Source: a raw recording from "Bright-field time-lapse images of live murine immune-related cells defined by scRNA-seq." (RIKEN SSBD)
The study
The depositors filmed single live mouse cells without labels, then isolated each with an automated cell picker and profiled it by single-cell RNA sequencing, which gave its type. One set covers three cell lines (T cell, leukemia, hematopoietic progenitor); another covers primary CD4+ T, CD8+ T and B cells from blood.

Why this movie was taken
It is one of many single-cell recordings pairing live images with a sequencing-based identity, not chosen for any event. This cell was assigned to the hematopoietic progenitor line; the lines were apparently imaged as a mixture (inferred from the file name). Greyscale bright field, Nikon Ti2-E inverted microscope, 20x objective, one focal plane; brightness is optical contrast and depends on focus, not a reporter. 30 frames, 1 min apart, 0 to 29 min. The 32 x 32 µm crop (0.08 µm per pixel as shown, enlarged 4x) appears re-centred on the cell in each frame, so travel across the dish cannot be read. Contrast is fixed; no frames were dropped or averaged. No treatment or stimulus is recorded; medium, temperature and substrate are unknown.

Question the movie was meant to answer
What do the outline, size and internal texture of this cell look like over 29 min, and do they change?

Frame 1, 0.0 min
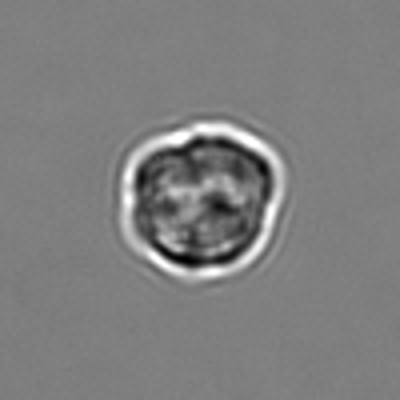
This hematopoietic progenitor is a suspension-type blood precursor, and it is alone in the field, rounded and apparently intact, about 11 to 12 µm across. In cells of this kind a large nucleus usually fills most of the volume, leaving a thin rim of cytoplasm with mitochondria and vesicles. Beneath the membrane, an actomyosin cortex pulls inward against internal pressure, which keeps an unattached cell nearly spherical. Where the cortex contracts, a furrow can form; where it weakens or detaches, the membrane can bulge. Actin polymerisation can also push out protrusions.

Here the cortex is not uniformly taut: the outline is gently lobed, with a shallow notch on one side and slight flattening elsewhere, but no tail, lamellipodium or large bleb. The continuous, sharp boundary suggests an intact membrane. The interior is mottled, with two darker patches that could be nucleoli, dense chromatin or organelle clusters; unlabelled contrast in one focal plane cannot separate these, and no nuclear envelope can be traced with confidence. A division furrow is possible but unsupported, since the notch is one-sided.

With no recorded stimulus, the movie probes baseline behaviour: whether the notch persists, whether the cortex remodels, and whether volume and contents hold steady over 29 min.

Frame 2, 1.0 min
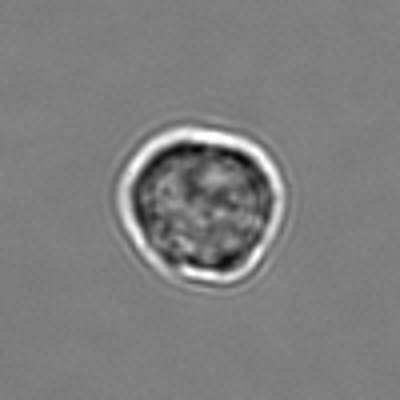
The progenitor's cortex is remodelling within a minute: the notch has gone, leaving at most a faint kink on a nearly straight stretch of membrane, while a small step has appeared well round toward the other pole, where the flanks have straightened and the cell narrows slightly. Local actomyosin contraction probably relaxed at the first site, letting internal pressure fill it out, while tension or membrane folding changed at the other. In suspended fibroblasts, cortical myosin II drives shape fluctuations on the scale of seconds (PMC4275901), so one minute is ample time. Overall width barely changes, so the cell reshapes without obvious swelling or shrinkage.

So quick a loss makes a division furrow still less likely, since a furrow would normally deepen. The two dark patches have also given way to finer mottling, so they need not have been fixed structures. Organelles may have moved, but the cell could equally have rolled or shifted in focus, which might also move the notch out of view. The rim's interruption at the new step does not by itself show rupture, as no contents are seen escaping.

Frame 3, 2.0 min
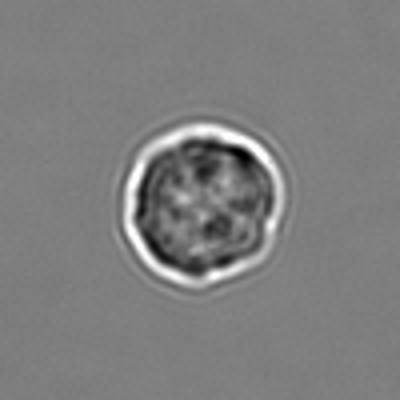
The progenitor's cortex keeps reshaping, now with several small deformations rather than one. The cell has become slightly narrower and longer, filling out the end that had tapered, so the outline is rounder overall while its area looks about the same. This suggests redistribution of contents under roughly constant volume. The flank that was straight a minute ago now has a shallow indentation, and between it and a kink at the cell's end the membrane forms a low, broad lobe. Uneven actomyosin tension could produce this, with pinched borders around a softer patch. The lobe is too shallow to call a bleb, and rolling could have brought a different part of the surface into profile.

Inside, compact dark patches stand out again, so the earlier finer mottling probably did not mean that such structures had dispersed; rotation or a focus change is more likely. Nucleoli or organelle clusters remain candidates, but these patches cannot be matched to the first pair.

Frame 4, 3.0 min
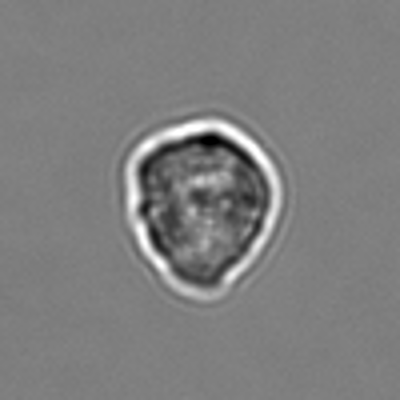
The progenitor has lost its near-round shape and become asymmetric along one axis: both flanks have straightened and converge on a narrow, blunt end, lengthening the cell by roughly a tenth while its projected area stays similar. Its contents have probably been redistributed rather than gained. Stronger actomyosin tension along the flanks could squeeze cytoplasm toward a softer cortical patch, and the tapered end does bow out between a step on one side and a slanting flank on the other, with a fainter rim. It could be an early bleb-like protrusion or a trailing, uropod-like end; without readable travel, front and rear cannot be assigned.

The broad lobe seen a minute ago has gone, and a small new notch indents the opposite flank. The interior is again finely mottled. Because taper and fine texture also appeared together at 1 min, the cell may be alternately showing different sides as it rolls, or shifting in focus, as well as deforming.

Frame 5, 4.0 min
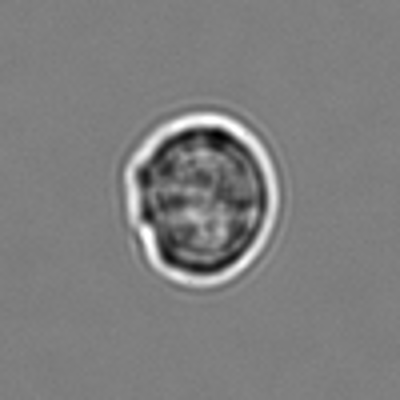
The progenitor has withdrawn its tapered end and rounded up, while a small, flat-topped lobe, about 5 µm wide and no more than about 1 µm high, now stands out from the flank that carried the notch. The notch lay close to what is now one edge of the lobe, so it may have been an early sign of that border. A weakened or locally detached patch of cortex, bulging between firmer neighbours under internal pressure, would fit a shallow bleb. A small actin-driven protrusion is also possible, and so is a fold rolled into profile, although the outline as a whole keeps its orientation, so the cell did not turn much within the plane.

The blunt end lasted too briefly to support the uropod-like reading. The cell is a few per cent shorter at nearly the same width, with no clear change in volume.

Dark bands lie across the middle of the cell and beneath the lobe, but the interior overall is no coarser than a minute ago, although the cell is rounder. That weakens the idea that roundness and coarse texture go together because the cell alternately shows two sides. A faint arc now runs inside part of the rim; it could be a nuclear edge, but diffraction fringes look similar.

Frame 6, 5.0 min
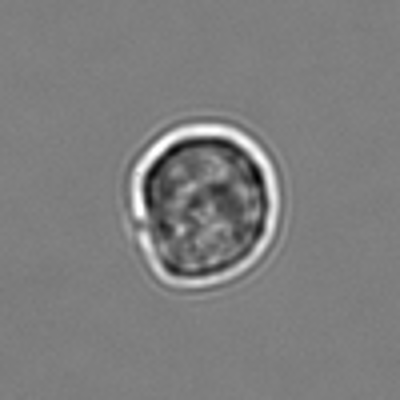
The progenitor has largely drawn in the shallow lobe: its raised shoulder has flattened into a gentle corner, and the two dark pockets beneath it have given way to an even inner rim. If the lobe was a bleb, the cortex probably reassembled under the membrane and actomyosin pulled it back; in other cells, blebs often retract within a minute or two. Rolling could also have turned the lobe out of profile.

One lobe border remains, as a sharp break in the rim near the former step. A persistent crease, with overlapping fringes, fits better than a rupture, since no contents escape. The opposite lower flank has straightened, so tension probably remains uneven.

The projected area is slightly smaller, perhaps by 5–10%. Rounding along the viewing axis or refocusing could do this, so it does not establish volume loss. The interior has a new, generally finer pattern, and the faint inner arc is no longer clear, weakening its reading as a nuclear edge.

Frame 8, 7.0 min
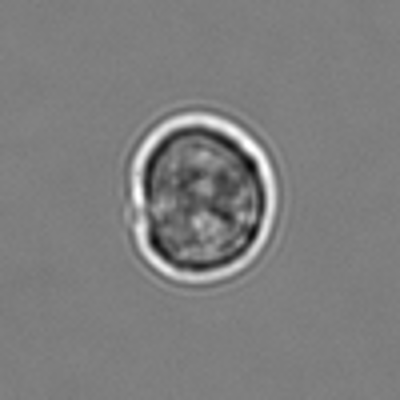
The progenitor has relaxed from an angular outline into a smooth oval, mostly by 6 min: the corner at its lower end and the straight flank beside it have bowed outward. Internal pressure probably rounded out these parts as local actomyosin tension eased. The opposite upper flank has instead flattened, then gained a slight shoulder by 7 min, so tension may have shifted around the cortex, although rolling could also present a different profile.

The broken rim sealed into a continuous kink at 6 min, then faded again at nearly the same place, with a faint speck just outside. A recurring crease or tiny protrusion fits better than rupture, since the cell neither collapses nor visibly leaks. The projected area has largely recovered, which weakens volume loss as the explanation for the dip at 5 min.

Inside, finer mottling gave way to a new dark streak and patches, but part of the pattern seems to carry over from each minute to the next without turning. With the crease also staying put, this argues against much in-plane rotation here and favours gradual rearrangement of the contents, though tilt and small focus changes remain possible.

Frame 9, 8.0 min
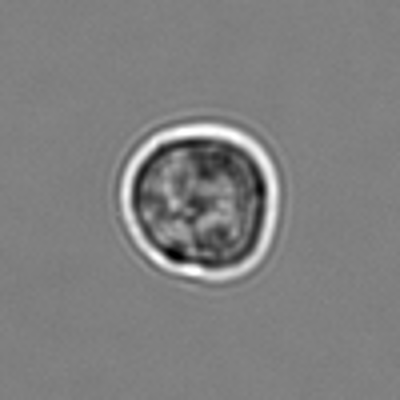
The progenitor has rounded up from an oval to a nearly circular profile, shortening by roughly 9% along its former long axis and widening by about 9%, so its projected area barely changes. More even cortical tension would do this by drawing in the ends while internal pressure pushes out the flanks. An end-on turn of the oval is less likely, since that should shrink the profile.

The creased flank now bows out smoothly, with its rim continuous and the speck gone, while a shallow kink over a compact dark spot marks the lower end. This could be a new fold where the cortex pinches locally, or the old crease carried round by rolling. The upper shoulder has also gone and a slight kink sits further round in the same direction. A counterclockwise turn of about 50–70° would account for both, which loosely favours rotation, but no internal patch confirms it.

Coarser mottling again accompanies the rounder shape, as at 2 min. A faint arc has returned inside one flank, still not separable from a fringe.

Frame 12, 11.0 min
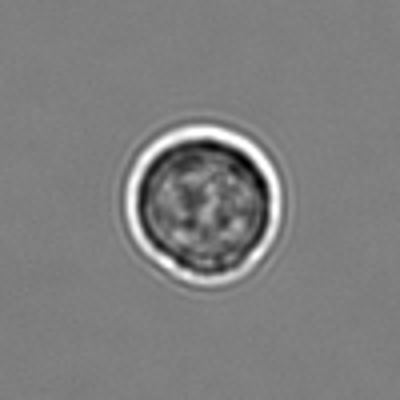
The progenitor briefly turns angular, then rounds up again, but one patch of its surface stays distinct. At 9 min several corners and shallow dents break the outline, and by 10 min the upper flank on one side is flat. By 11 min that flank has bowed out again, probably as local actomyosin tension eased, with little change in projected area.

The lower end, where the kink lay at 8 min, instead carries a low cap about 4–6 µm wide between two creases through 11 min. Inside, much of the pattern can be followed after a turn of roughly 20° counterclockwise by 10 min and about 20° back by 11 min, and the better-defined edge of the cap shifts in the same directions. The cell therefore seems to rock gently while keeping the same face in view, which argues against rapid rolling as the main cause of the reshaping here. A softer cortical patch pinched at its borders would fit the cap, but it outlasts a typical bleb. A short bright streak inside it at 9 min, gone by 10, could be a fold or vesicle.

Slightly finer mottling now accompanies the round shape, weakening the earlier link between roundness and coarse texture. The inner arc closely parallels much of the rim, favouring a diffraction fringe over a nuclear edge.

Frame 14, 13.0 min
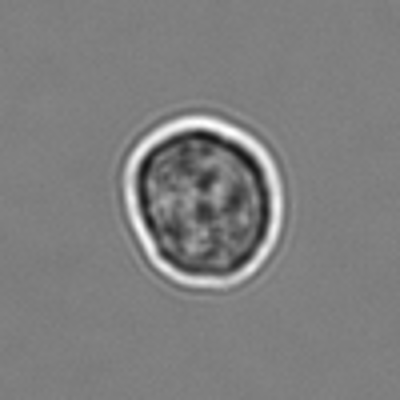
The progenitor loses its low cap as a separate feature and becomes a tapered oval, while one border of that cap persists as a crease. By 12 min the opposite crease has smoothed and the cap has merged into a rounder lower end, probably as cortical tension evened out there. The remaining crease briefly deepens into a notch with a broken inner rim. By 13 min it has opened into a shallow kink along a straightened flank, and the cell is about 7% longer than at 11 min, with a flattened, narrower lower end. Tension along that flank could be pushing contents along the axis.

The crease hardly shifts between 12 and 13 min, and the internal pattern also largely keeps its layout in that minute, so this change of shape is deformation of the cell rather than a roll. The notch is still one-sided and transient, unlike a division furrow.

The projected area rises by about 10% from 11 min, mostly by 12 min, giving the largest profile so far. The rim also weakens, so flattening toward the substrate or refocusing could explain this without swelling. Compact dark patches stand out again; their short persistence fits real structures rather than optical flicker, but does not identify them.

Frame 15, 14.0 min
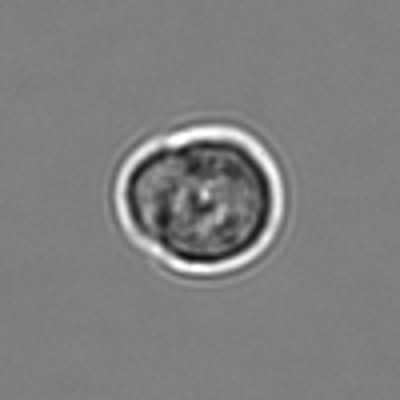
The progenitor reorganises its surface strongly within this minute: it draws in its former long axis by about 14%, widens slightly across it, and pushes out a broad lobe on the flank beside the persistent crease. That crease deepens in nearly the same place, and a new step interrupts the opposite rim, so the lobe now has two borders, roughly 8 µm apart. A partial belt of actomyosin between them could squeeze contents into a softer region of cortex. The lobe lies across the crease from the earlier cap, so it is probably a new bulge. Its finely textured interior suggests fewer large organelles, as in a broad bleb, with a dark streak near its base.

The paired indentations make a division furrow worth reconsidering, but they are shallow, off-centre and seen only once. Rolling could also have contributed.

Projected area falls by roughly 10% as the rim sharpens; rounding along the viewing axis or refocusing could explain this without volume loss. A new bright central spot could be a vesicle or droplet.

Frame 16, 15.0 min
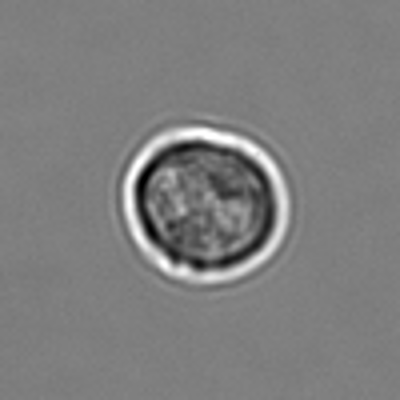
The progenitor reabsorbs its broad lobe and returns to a rounder profile, widening by about 7% across the former short axis while the long axis hardly changes. Tension in the partial belt at the lobe's base has probably eased, letting internal pressure push the flanks out again. The upper step has smoothed away, leaving only a faint shoulder farther along the rim. The lower crease survives as a sharp, bead-like break slightly closer to the cell's lower end, probably a tight fold or tiny protrusion.

If these are the same two borders, they have moved apart in opposite directions around the outline, which simple in-plane rotation would not do; out-of-plane rolling remains possible. The constriction did not deepen, so a division furrow again looks unlikely.

Projected area recovers by roughly 5%, weakening volume loss as the cause of the dip at 14 min. The bright central spot and dark streak have gone, and a dark wedge now appears inside the opposite half; neither organelle movement nor a focus change can be excluded.

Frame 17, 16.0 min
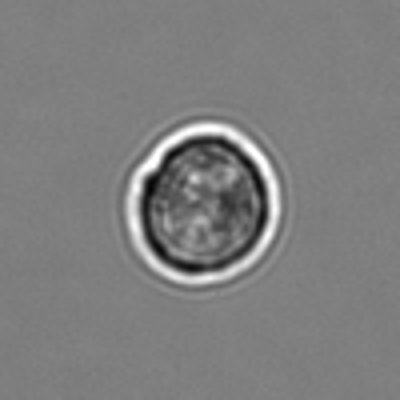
The progenitor has changed the position of both its crease and its long axis, either by turning clockwise within the plane of view, by remodelling its cortex, or both. The bead-like fold has vanished from the lower end, and a shallow step now breaks the upper flank roughly 100–115° farther round. The longer axis has swung by about 90°. Inside, the dark wedge and several bright patches match best after a clockwise turn of about 75°, though only a little better than unrelated views of the cell would. Fluid movement could passively turn a weakly attached cell like this; whether it is attached is not known.

The three estimates differ, so a rigid turn cannot be the whole explanation. The cortex has probably also remodelled, since the tight fold now appears as an open step and the outline is slightly narrower than rotation alone predicts. Independent smoothing of one crease and formation of another is equally possible, because one-minute sampling misses the path between them. Projected area falls by about 5%, within earlier fluctuations, and the shallow, one-sided step again does not resemble a division furrow.

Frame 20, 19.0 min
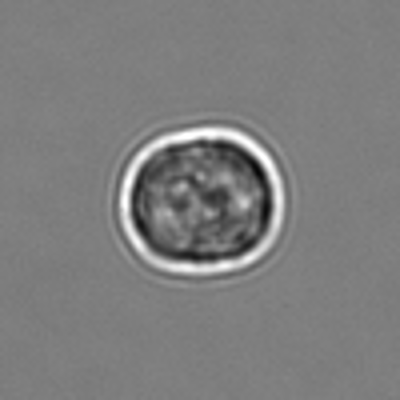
The progenitor tightens and releases its cortex at recurring sites, then draws in its long axis and smooths into an oval. The upper-flank step opens into a straight flank by 17 min, while a small bead marks the lower end. By 18 min a deeper notch has returned at nearly the step's old position, below a tapered cap. Pulsed actomyosin contraction at a weak or folded patch would fit this reversal, and a speck outside the notch could be a tiny protrusion or a fringe.

The crease appeared near the lower end at 15 and 17 min but on the upper flank at 16 and 18 min, while from 16 to 18 min part of the internal pattern kept its place. The cell was therefore probably not swinging back and forth, and two separate folding sites explain the alternation better than a travelling single crease.

By 19 min the notch is only a faint dent, and the cell is about 11% shorter and 7% wider. Released tension could do this; out-of-plane rolling remains possible. Projected area stays within about 3% over these three minutes, so there is no sign of volume loss. The brief, one-sided notch again argues against division. Coarse dark patches reappear as the inner rim thins, so focus may contribute.

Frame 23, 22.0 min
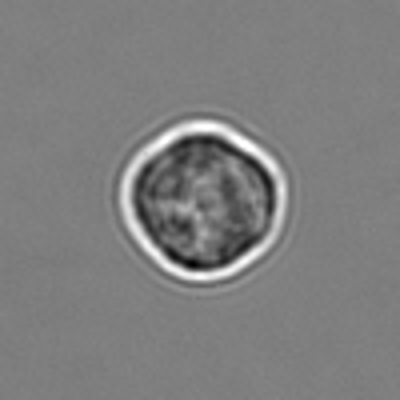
The progenitor tightens its cortex again on the upper flank, then spreads its deformation around the outline, becoming angular by 22 min. The faint dent left at 19 min deepens into a clear notch at 20 min, shallows into a step by 21 min, and remains only as a straightened, slightly concave flank. The notch lies about 30° clockwise of the one at 18 min and the step some 10° further, so this is not exactly the same point of the outline. Either a weak or folded patch under pulsed actomyosin tension is being carried slowly round by the cell, or contraction is restarting beside the earlier site; a fold rolling in and out of profile is still possible.

At 20 min a second shallow dent lies roughly opposite, but both fade instead of deepening, again unlike a division furrow. By 22 min several flanks have flattened, leaving a low dome on the upper side between two of them, probably a softer region between tenser ones.

The cell is about 10% taller with little change in width. Its projected area rises by only about 3%, so swelling need not be invoked. The coarse dark patches cannot be identified.

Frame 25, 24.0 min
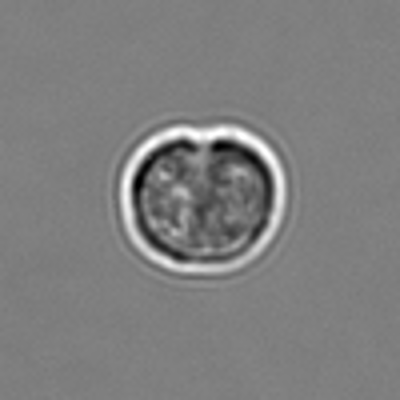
The progenitor concentrates its deformation into one sharp cleft while the rest of its cortex rounds up. At 23 min it is still angular, but a small step breaks the upper end and a kink marks the lower end. By 24 min the step appears to have deepened into a notch with an interrupted inner rim, the kink has flattened, and the flanks bow out smoothly. Local actomyosin contraction at a fold probably pulls the surface inward while tension evens out elsewhere. The notch lies about 20° clockwise of the step, and the internal pattern fits a clockwise turn of about 10–15° over the same minute, so the cell may have turned slightly as the fold deepened. The notch lies where the low dome stood at 22 min, so that dome was not a lasting soft region.

A faint band runs inward from the notch, perhaps a membrane fold passing over or under the cell; an indented nucleus is possible but not resolved. The cleft resembles a furrow, but the opposite side is only flattened and no separated chromosomes can be seen, so division remains unsupported.

The cell is about 9% shorter than at 22 min at unchanged width. Rounding along the viewing axis could explain this without volume loss.

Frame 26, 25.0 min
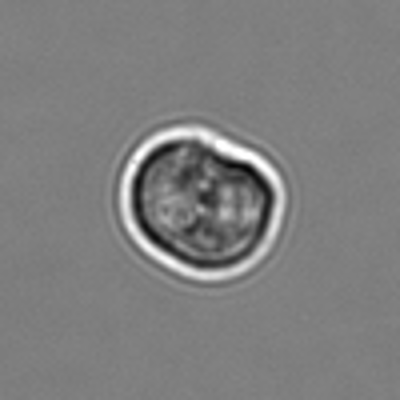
The progenitor releases its sharp cleft within a minute, opening it to one side into a shallow, slightly concave flank about 4–5 µm long. The steep border of this flank lies close to the old notch, where the inner rim is still weak, so the same fold has probably partly unfolded as tight actomyosin contraction eased or spread along the neighbouring cortex. Similar notches opened into straight flanks by 13 and 22 min, which supports repeated tightening and release. Rolling could instead be showing the fold obliquely.

The lower flank roughly opposite has also straightened, while the lower end bulges outward and the cell grows about 5% taller at nearly unchanged width. Contents were probably shifted away from the indented side, with little sign of net volume change. The cleft widened instead of deepening, further weakening division as an explanation.

The faint band running inward has gone, so it gives no support for a lasting nuclear indentation. New central dark patches and bright spots cannot be matched to earlier ones; focus or rotation may contribute.

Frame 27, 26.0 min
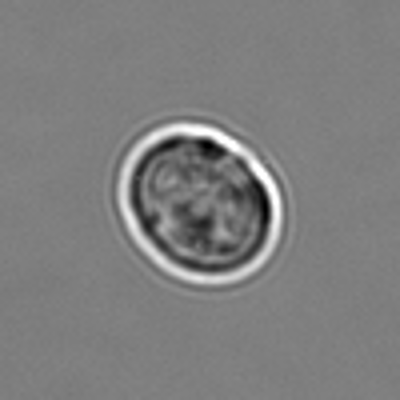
The progenitor continues to unfold its indented flank, which has pushed outward from a concave hollow to a nearly straight edge, leaving only a faint crease partway along. Actomyosin tension there has probably eased further, letting internal pressure refill the hollow. Release has thus run from cleft to shallow hollow to near-flat over two minutes. Meanwhile the centre of the deformed stretch has moved clockwise, by roughly 45° since the cleft. A relaxing fold that spreads to one side would do this; so would a slow in-plane turn, or a contraction travelling along the cortex. In detached Dictyostelium cells, concave and convex deformations do travel along the surface with cortical actomyosin flow (PMC12849310). The internal pattern is too changed to show which applies here, and out-of-plane rolling could also carry a fold out of profile.

The opposite lower flank stays gently flattened, so the cell becomes a smooth oval lying parallel to these two flanks. It is about 5% taller at unchanged width, and its projected area rises by about 5%, largely because the hollow has filled; swelling is not needed to explain this.

A compact dark pocket now sits just under the membrane near the former notch, beside a gap in the inner rim. It could be residual folded membrane or an organelle cluster. The rest of the interior is rearranged, so tilt or focus may contribute.

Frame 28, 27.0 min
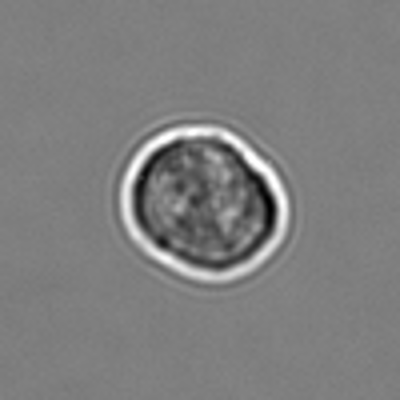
The progenitor puts its surface back under uneven tension: the smooth oval turns angular, with shallow dents on both long flanks. The faint crease on the upper flank has deepened into a small step slightly farther round, and the opposite flank has gone from gently flattened to slightly hollow. Local actomyosin contraction at these sites would displace contents toward softer cortex, which fits the fuller shoulder beyond the step and the blunt corner at the lower end. The unfolding at 26 min was therefore only a brief pause in remodelling. Rolling may also have contributed.

The paired dents recall those at 20 min, but the cell is still about 10 µm across between them, so they are not evidence of division. It is only about 3% wider and 3% shorter, with no clear change in volume.

The dark pocket beneath the former notch has gone and the inner rim there is continuous, so residual folding fits better than a lasting organelle cluster. A compact spot now underlies the opposite dent, while the interior is more finely mottled; focus may contribute.

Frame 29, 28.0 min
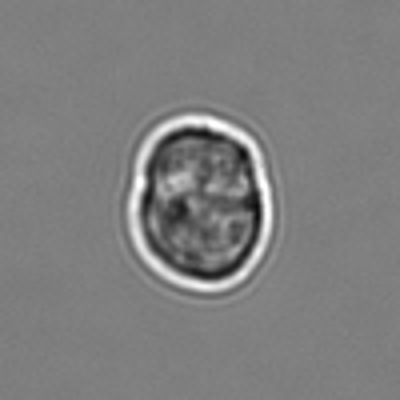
The progenitor becomes a longer, lopsided oval with a shallow waist, its smaller upper end set off from a broader lower end. Its long axis has swung clockwise by roughly 55–60° to stand nearly upright, so the cell is about 15% narrower side to side and 14% taller. A partial belt of actomyosin across the waist would squeeze contents toward both ends. Some clockwise in-plane turning may have carried the earlier dents round, continuing the shift of the upper indentation since 24 min, but one dent has moved about twice as far as the other, so rigid rotation alone does not fit. Projected area changes by only a few per cent, giving no sign of volume change.

A small step now marks the upper end, probably another fold. Inside, coarse patches return, with a dark band reaching inward from one side of the waist. It could be folded membrane or clustered organelles.

The paired indentations make a furrow worth reconsidering, but the cell is still about 10 µm across there, and no separated chromosomes can be seen.

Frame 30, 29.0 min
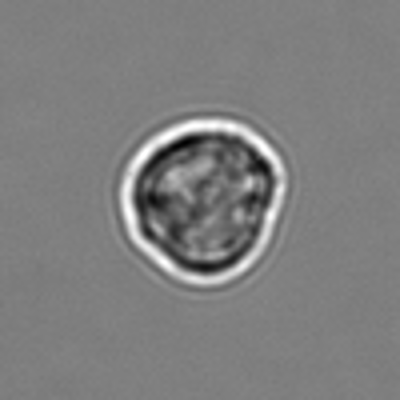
The progenitor relaxes its waist within a minute and reverses its lopsidedness: the upper half, the smaller one at 28 min, is now the broader, above a tapered lower end. The cell is about 15% wider and 7% shorter. Easing of the actomyosin belt probably let internal pressure push the former waist outward. New tension along a flattened lower flank, and a slightly hollow one opposite, could shift contents upward into the blunt shoulder. Both indentations lie nearer the lower end than before, so in-plane rotation alone does not fit.

Inside, several features hold their places through this minute: a bright patch in the upper half, a dark patch near one flank and another near the opposite rim, where the inward band has shrunk back. This continuity argues against a large roll, so the waist was probably released by real deformation of the cell. It also means the band need not have been only a transient fold; organelles gathered near the rim would fit as well.

Projected area rises by only about 2–3%, within earlier fluctuations. The loss of the waist again argues against division.

Over 29 min, the cell repeatedly reshapes without sustained polarity, division, visible rupture or a clear net size change. Its internal texture also varies, but the structures behind it remain unidentified.

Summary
This hematopoietic progenitor is a roundish, suspension-type cell. Its outline probably reflects a balance between internal pressure and a contractile actomyosin cortex, although neither was labelled or measured; in suspended fibroblasts, cortical myosin II does drive such shape fluctuations (PMC4275901). For 29 min it reshaped from minute to minute without settling into a polarised form. It tapered at 3 min, raised a shallow lobe at 4 min and had largely withdrawn it by 5 min, leaving a crease. It was nearly circular at 8 min, then carried a low cap through 11 min and showed its largest profile at 13 min. At 14 min it pushed out a broad lobe between two indentations, and by 15 min had reabsorbed it. Indentations deepened and opened again around 18–22 min, and a sharp cleft at 24 min had widened by 25 min and nearly flattened by 26 min. A shallow waist at 28 min relaxed by 29 min. Over the last ten minutes or so the upper indentation also shifted clockwise around the cell. Local contraction and release could explain this, with slow turning or rolling as a contributor. The cell neither divided nor visibly ruptured.

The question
The movie answers partly. Outline is answered clearly: it stays roundish, about 11–12 µm across, but changes repeatedly, as the lobed (0 min), creased (5 min), two-lobed (14 min), cleft (24 min) and tapered (29 min) profiles show. Projected size varies over a range of about 11% without a clear trend. One focal plane cannot turn this into volume, since focus and height also affect the profile. Texture changes too: dark patches, finer mottling and a bright spot (14 min) come and go. In some minutes the layout partly carries over (9–11, 12–13, 28–29 min), but resemblance is lost within about two to three minutes. The rim stays about equally sharp throughout, so defocus alone is unlikely to explain this; movement of contents and tilt probably contribute. What the structures are remains unanswered. Of three other progenitor cells filmed the same way, one was similarly round with small dents, one round with a rougher edge, and one elongated with a knob at each end, so roundness alone does not define this line.

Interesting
1. The upper indentation shifted clockwise by roughly 15–20° per minute from 23 to 29 min, about 1.5–2 µm per minute along the rim, while deepening and opening. The whole cell may be turning slowly, as the contents suggest at 23–24 min, or contraction may travel along the cortex, as in detached Dictyostelium (PMC12849310) and mouse blastomeres (PMC8982894). Confidence is moderate for the shift, low for its cause. Film labelled F-actin and myosin II in 3D every few seconds, with and without a myosin inhibitor; surface beads would reveal turning.

2. The 14 min lobe has a relatively even interior, with a dark streak near its base. A broad bleb could be excluding large organelles or the nucleus. Confidence is low, from one frame. Membrane, actin, nuclear and mitochondrial dyes would show whether the cortex is detached and organelles are held back.

3. A faint band runs inward from the 24 min cleft and has gone by 25 min. It could be a membrane fold or a brief nuclear indentation. Confidence is low, since optics could produce it. Confocal stacks with membrane and nuclear-envelope labels would distinguish these.

